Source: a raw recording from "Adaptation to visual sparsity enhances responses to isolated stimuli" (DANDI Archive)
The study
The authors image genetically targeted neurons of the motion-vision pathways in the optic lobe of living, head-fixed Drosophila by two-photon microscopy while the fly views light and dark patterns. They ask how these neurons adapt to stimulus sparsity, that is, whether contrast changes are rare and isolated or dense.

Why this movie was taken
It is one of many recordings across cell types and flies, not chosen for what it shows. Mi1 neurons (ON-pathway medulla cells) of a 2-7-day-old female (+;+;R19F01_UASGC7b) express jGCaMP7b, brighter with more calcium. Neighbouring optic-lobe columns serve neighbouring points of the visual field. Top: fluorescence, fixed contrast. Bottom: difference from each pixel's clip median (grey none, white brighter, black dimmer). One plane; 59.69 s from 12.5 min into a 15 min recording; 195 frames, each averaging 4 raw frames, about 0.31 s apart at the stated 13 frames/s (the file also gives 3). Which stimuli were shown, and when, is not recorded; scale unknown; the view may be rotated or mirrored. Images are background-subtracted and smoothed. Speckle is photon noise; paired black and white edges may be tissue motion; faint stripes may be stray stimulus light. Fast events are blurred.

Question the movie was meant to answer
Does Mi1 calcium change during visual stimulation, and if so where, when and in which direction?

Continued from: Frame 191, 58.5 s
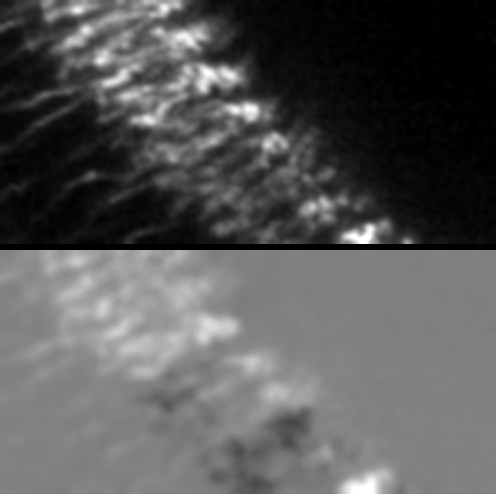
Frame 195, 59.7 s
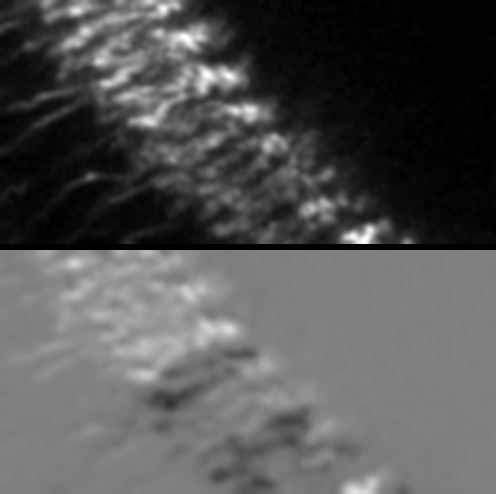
Mi1 drive again divides at a border between columns after the shared rise. Half of the layer stays above median, dipping with a shared fall at 59.1 s and partly recovering, and an arbor at the face opposite the thin processes is still high at 59.7 s. The columns beside it lose calcium: a weak low patch at the thin-process face deepens from 59.1 s to about 20% below median and extends in a band toward the opposite face. Local dimming that restores inhibition of Mi1 could cause this, next to points still receiving ON drive or slowly losing it. Paired edges mean movement sharpens the border, especially at the face opposite the thin processes, but the deepening patch persists through three frames.

The far-end arbor weakens by 59.1 s yet remains raised, while the low columns near it stay low.

Across the clip, Mi1 calcium therefore rises and falls both locally and across much of the layer, with brief shared rises and falls superimposed on longer local states. Without a stimulus record, visual input remains the probable rather than demonstrated cause.

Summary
Mi1 neurons carry light-increment (ON) signals through the medulla, about one cell per retinotopic column. In other work, light hyperpolarises L1 and relieves inhibition of Mi1, which depolarises, gains calcium and feeds T4; both glutamate and GABA receptors are needed for normal ON responses (PMC6845231). Here jGCaMP7b shows two overlapping patterns. Adjoining columns hold raised or lowered calcium for seconds, often in strips crossing the layer from face to face with borders that stay in place. One strip is low to 8 s and again around 20 and 27–33 s, then keeps more calcium than its neighbours for most of about 39–50 s. Columns beside it are high for most of 15–27 s and low after about 41 s. Superimposed are changes shared by nearly the whole layer, often 10–20% of its median within one 0.3 s step, in both directions: rises at 8.3, 10.8, 14.8, 21.2, 54.5 and 58.2 s, falls at 18.2, 36.3, 50.8 and 56.0 s. The layer is highest near 15–17, 21–23 and 33.5 s and lowest near 53–54 s. By 59.7 s half is raised beside a deepening low band. Local light and dark inputs plus wider ones probably explain this, with sensor decay slowing the falls.

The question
The movie answers this partly. Mi1 calcium clearly changes in both directions. Local opposite states appear at 0.0, 18.2, 44.3 and 59.7 s, with neighbouring columns above and below median. Sideways movement explains neither the local states nor the shared steps. Shared rises are most convincing as calcium at 14.8, 21.2 and 33.2 s, when columns crossing the layer gain several times more than others, as separate cells would. The more even steps, including the rises at 54.5 and 58.2 s and the falls down to 53.2 and 54.2 s, could be wide-field responses but could also include brief focus changes. Shared steps of similar size occur in three other flies, so they are not peculiar to this recording. Without stimulus times, the movie cannot show that visual input caused these changes, measure response latency or test adaptation to sparsity. The clip median is not a resting baseline, so "low" need not mean inhibited.

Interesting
1. Columns reverse their relative state. Arbors about 20% low at 0.0 s are raised at 44.3 and 59.7 s, while many raised at 0.0 s end low. This could reflect changing local stimuli, adaptation or slow focus drift. The reversal is fairly certain, its cause is not. Repeating one stimulus with a calcium-insensitive reference fluorophore would separate these.

2. Low or raised arbors often line up at both faces, suggesting that calcium is largely shared through a single Mi1 cell. I am moderately sure, because cell boundaries are unresolved. Sparse labelling and single-column stimulation would test whether the arbors of one cell can act independently.

3. Shared changes seem to add to local states, since low columns change along with the rest yet usually stay lowest. They may be full-field responses, but behavioural state, wide-field neuromodulation or axial movement could contribute. I am unsure about the cause and whether summation is linear. Crossing local with full-field contrast, while tracking behaviour, including darkness and imaging a reference fluorophore, would test this.

